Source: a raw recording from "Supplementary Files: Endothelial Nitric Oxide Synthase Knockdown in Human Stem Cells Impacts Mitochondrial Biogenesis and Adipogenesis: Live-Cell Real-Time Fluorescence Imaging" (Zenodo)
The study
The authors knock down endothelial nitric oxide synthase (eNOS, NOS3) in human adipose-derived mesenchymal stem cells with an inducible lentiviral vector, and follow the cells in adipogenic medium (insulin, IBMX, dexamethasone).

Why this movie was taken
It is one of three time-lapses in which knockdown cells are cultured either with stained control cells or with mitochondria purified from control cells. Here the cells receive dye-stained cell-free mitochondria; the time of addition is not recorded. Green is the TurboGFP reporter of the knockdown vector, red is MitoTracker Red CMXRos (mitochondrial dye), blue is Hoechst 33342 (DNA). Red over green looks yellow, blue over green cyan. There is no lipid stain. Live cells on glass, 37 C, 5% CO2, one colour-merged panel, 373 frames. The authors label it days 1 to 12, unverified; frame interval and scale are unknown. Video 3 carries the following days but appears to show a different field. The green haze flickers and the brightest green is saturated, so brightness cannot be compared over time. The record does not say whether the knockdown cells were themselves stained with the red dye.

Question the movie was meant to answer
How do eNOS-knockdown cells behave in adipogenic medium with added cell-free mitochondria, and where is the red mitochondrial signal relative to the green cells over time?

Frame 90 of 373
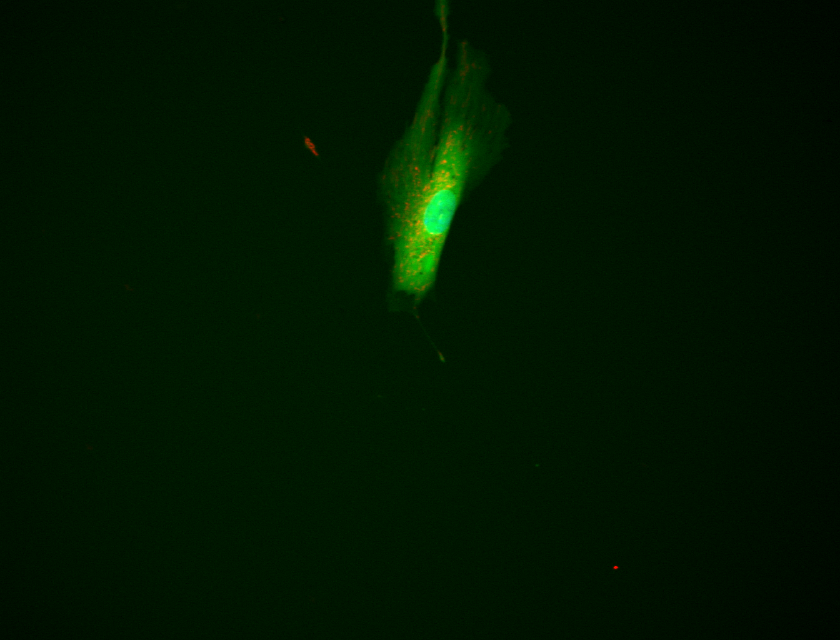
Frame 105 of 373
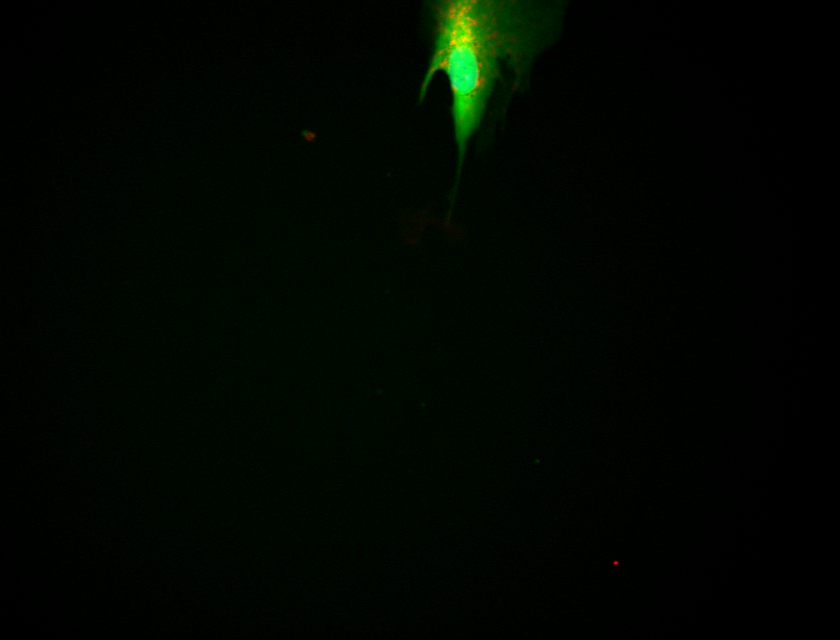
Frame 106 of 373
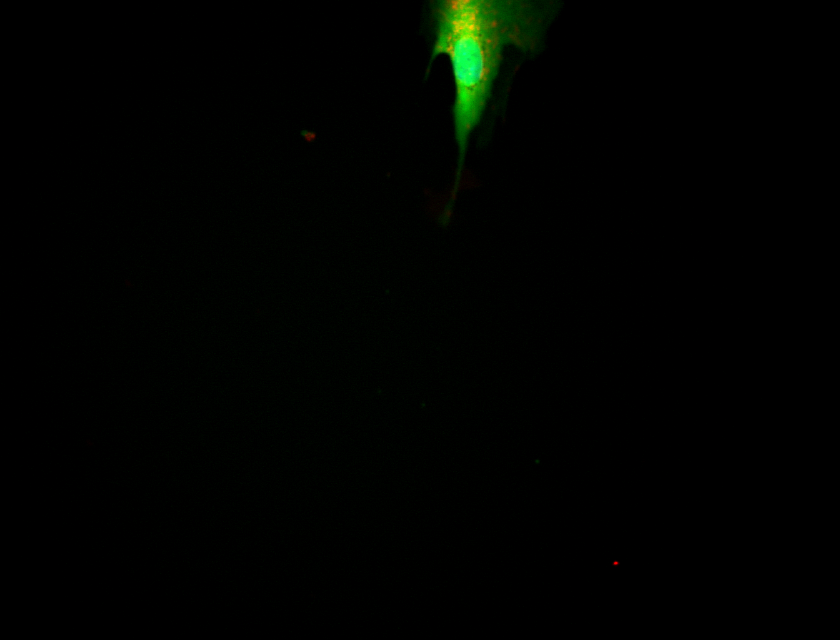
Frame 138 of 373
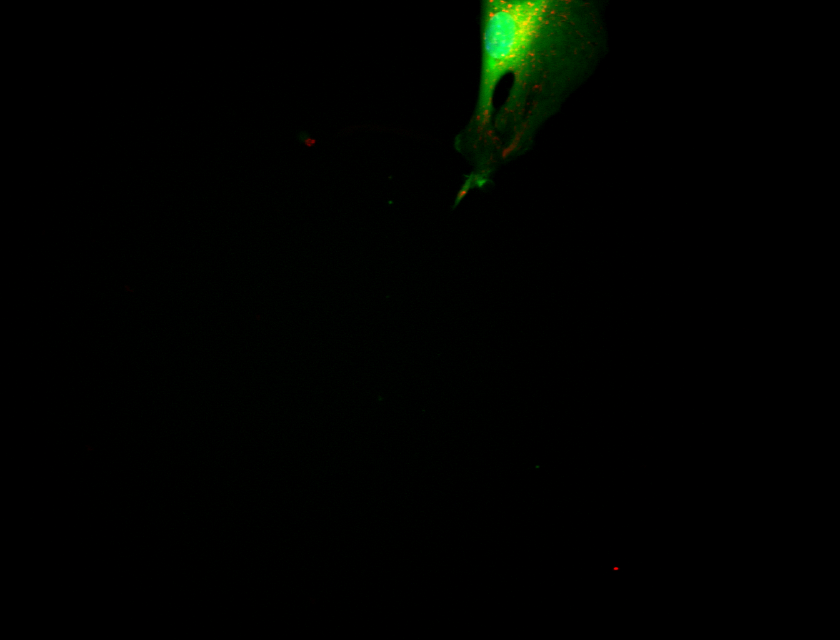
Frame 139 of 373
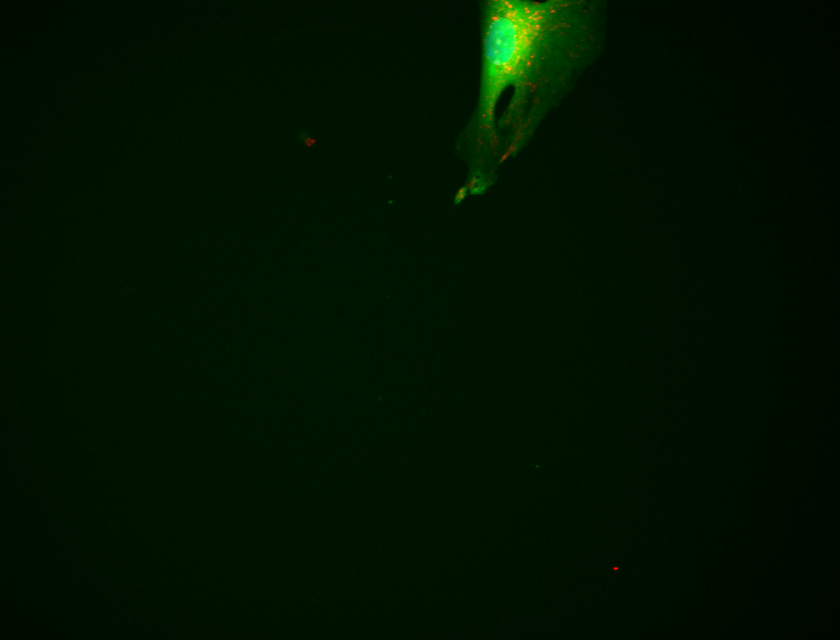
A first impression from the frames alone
MitoTracker changes from a threaded network to sparse, separate grains. Frames: at 22-90 MitoTracker forms long threads and branched strings that reach into the lamellae, and at 146-147 it still lines the tail in strings. From about 192 to the end it is mostly isolated grains near the nucleus, although the nuclear edge is sharp, so defocus alone does not explain it. The notes mention grains locally but never treat this as a lasting change. Known: mitochondria can fragment under stress, low energy or repeated illumination, and a retained dye can end up in lysosomes. Inference: the cell's mitochondria may have fragmented, or dyed organelles may have been diluted among unlabelled new ones or delivered to lysosomes. Added mitochondria that stay as grains are also possible, but no entry is seen. Bright TurboGFP could hide thin threads in the merged image.

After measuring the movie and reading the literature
Stem cell's dyed mitochondria shift from threads to grains
In the one stem cell that could be followed, the red-dyed mitochondria form a web of long threads from the first frame, shorten over roughly the first third to half of the movie, and stay as short grains in the thin parts of the cell to the end; why this happens was not tested.

What could not be tested comes first. This is one cell in one movie, with no lysosome marker, second mitochondrial marker, unilluminated control or eNOS-intact control. The cause, and whether late grains are mitochondria, are therefore open.

What is seen: the mitochondrial web of this stem cell is fully dyed at frame 1. It shortens from long threads to rods by about frames 82-145 and to grains by about 171-185. In the thin, weakly green parts, elongated objects fall from 37% at frames 1-20 to 20% at 61-80, 7% at 101-112 and 3-8% thereafter, and long-end length falls from 19 to about 5 px. Frames matched for cell area agree, as do nine threshold settings.

Could the image processing have made this? The file is a shrunk, merged, 8-bit single-plane widefield-type movie, so overlapping mitochondria merge and clipping occurs. But dimming, haze, blur or JPEG compression of early frames does not turn threads into grains, while digital cutting does. The focus references do not worsen. Processing is an unlikely source in the thin zone. In the thick zone it cannot be ruled out: length there shows no trend, and whole-cell long-object area partly rebounds near the end. The claim is limited to the periphery of this cell.

Corrections: the change starts at the beginning of the movie and is mostly finished by frame 112; the signal does not clearly gather at the nucleus.

The best reading is fragmentation of the cell's own dyed network together with loss of dyed material. The gradual series supports fragmentation. Against fragmentation alone, grain density does not rise as cutting would predict, granular red falls a third and skeleton length per area halves. Retained dye in lysosomes or old organelles, with a new unlabelled network unseen, remains a serious rival; a red clump outside the cell stays visible for some 280 frames. Light and dye stress is an ordinary candidate cause. The nearest paper opened, PMC11853634, shows CMXRos and light beading fibroblast mitochondria, but quickly and reversibly.

The source paper reads red dots in green cells as incoming cell-free mitochondria and says knockdown cells lack well-stained mitochondria. In this cell a stained network precedes the grains, so red grains here are not by themselves evidence of uptake. How the network was stained is unknown; direct staining and dye transfer are both possible, and uptake before the movie is not excluded. The passages read do not report the change. The value is cautionary.

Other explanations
1. Dye retention as the main event: old label left in lysosomes or aged organelles while unlabelled new mitochondria keep a network that is no longer visible, about 0.33. For: density does not rise, granular red falls, diffuse red rises slightly (4.9 to 6.7-7.2), and an immobile red clump outside the cell stays visible from frame 96 to 373, so late red need not mean living mitochondria. Against: intermediate rods, peripheral grains. No test here separates it from fragmentation.
2. Added cell-free mitochondria supplying the grains, about 0.04. Against: network present at frame 1; total red in the cell does not rise (306 to about 252; brightness is only a weak guide). Uptake before frame 1, or of a few particles, is not excluded.
3. Focus, dimming, GFP bleed-through, compression, thickness, about 0.03 for the thin zone. Overlap does obscure the thick zone.
4. A different cell after frames 113-133: would not matter for the fall, which was nearly complete by 112, but would affect 'lasting'.

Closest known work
Nearest: PMC11853634 (opened). Red mitochondrial dyes including CMXRos plus light turn fibroblast mitochondria into pearl necklaces. Same: same dye, light-linked beading in a stromal-type cell. Different: seconds to a minute, reversible, membranes intact, mainly fission-impaired or severely starved cells. Left as new here: only a slow, lasting thread-to-grain course in one hMSC, cause unknown.
PMC10917768 (opened): Mitotracker Red moves between cells without mitochondria, depending on contact. PMC13030966 (opened): MitoTracker reaches neuronal mitochondria from astrocytes or medium, independently of mitochondria. Same: a way a recipient network can become stained. Different: cells; no fragmentation course in the passages read.
PMC3800007 (opened): adipogenic hMSCs gain mitochondrial mass; no network length in the passages read.
PMC8161535 (abstract only): mitochondria are vulnerable to photodamage.
Searches on adipogenesis and mitochondrial dynamics, eNOS loss and fragmentation, MitoTracker retention, and light damage gave no direct match; they were limited.

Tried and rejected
Global percentile and Otsu thresholds give late 'long' objects that on inspection are merged perinuclear masses; replaced by local-contrast thresholds and the low-green zone, and reported as a contrary measure. My earlier argument that constant grain density favours fragmentation is withdrawn: digital cutting raises density. Per-frame red rescaling: the maximum falls to about 46 in defocused frames, so red is not simply stretched to its maximum, but bright objects clip, so absolute brightness is not relied on. A check printed nothing and was redone. Motion of late grains not analysed, as the interval is unknown.

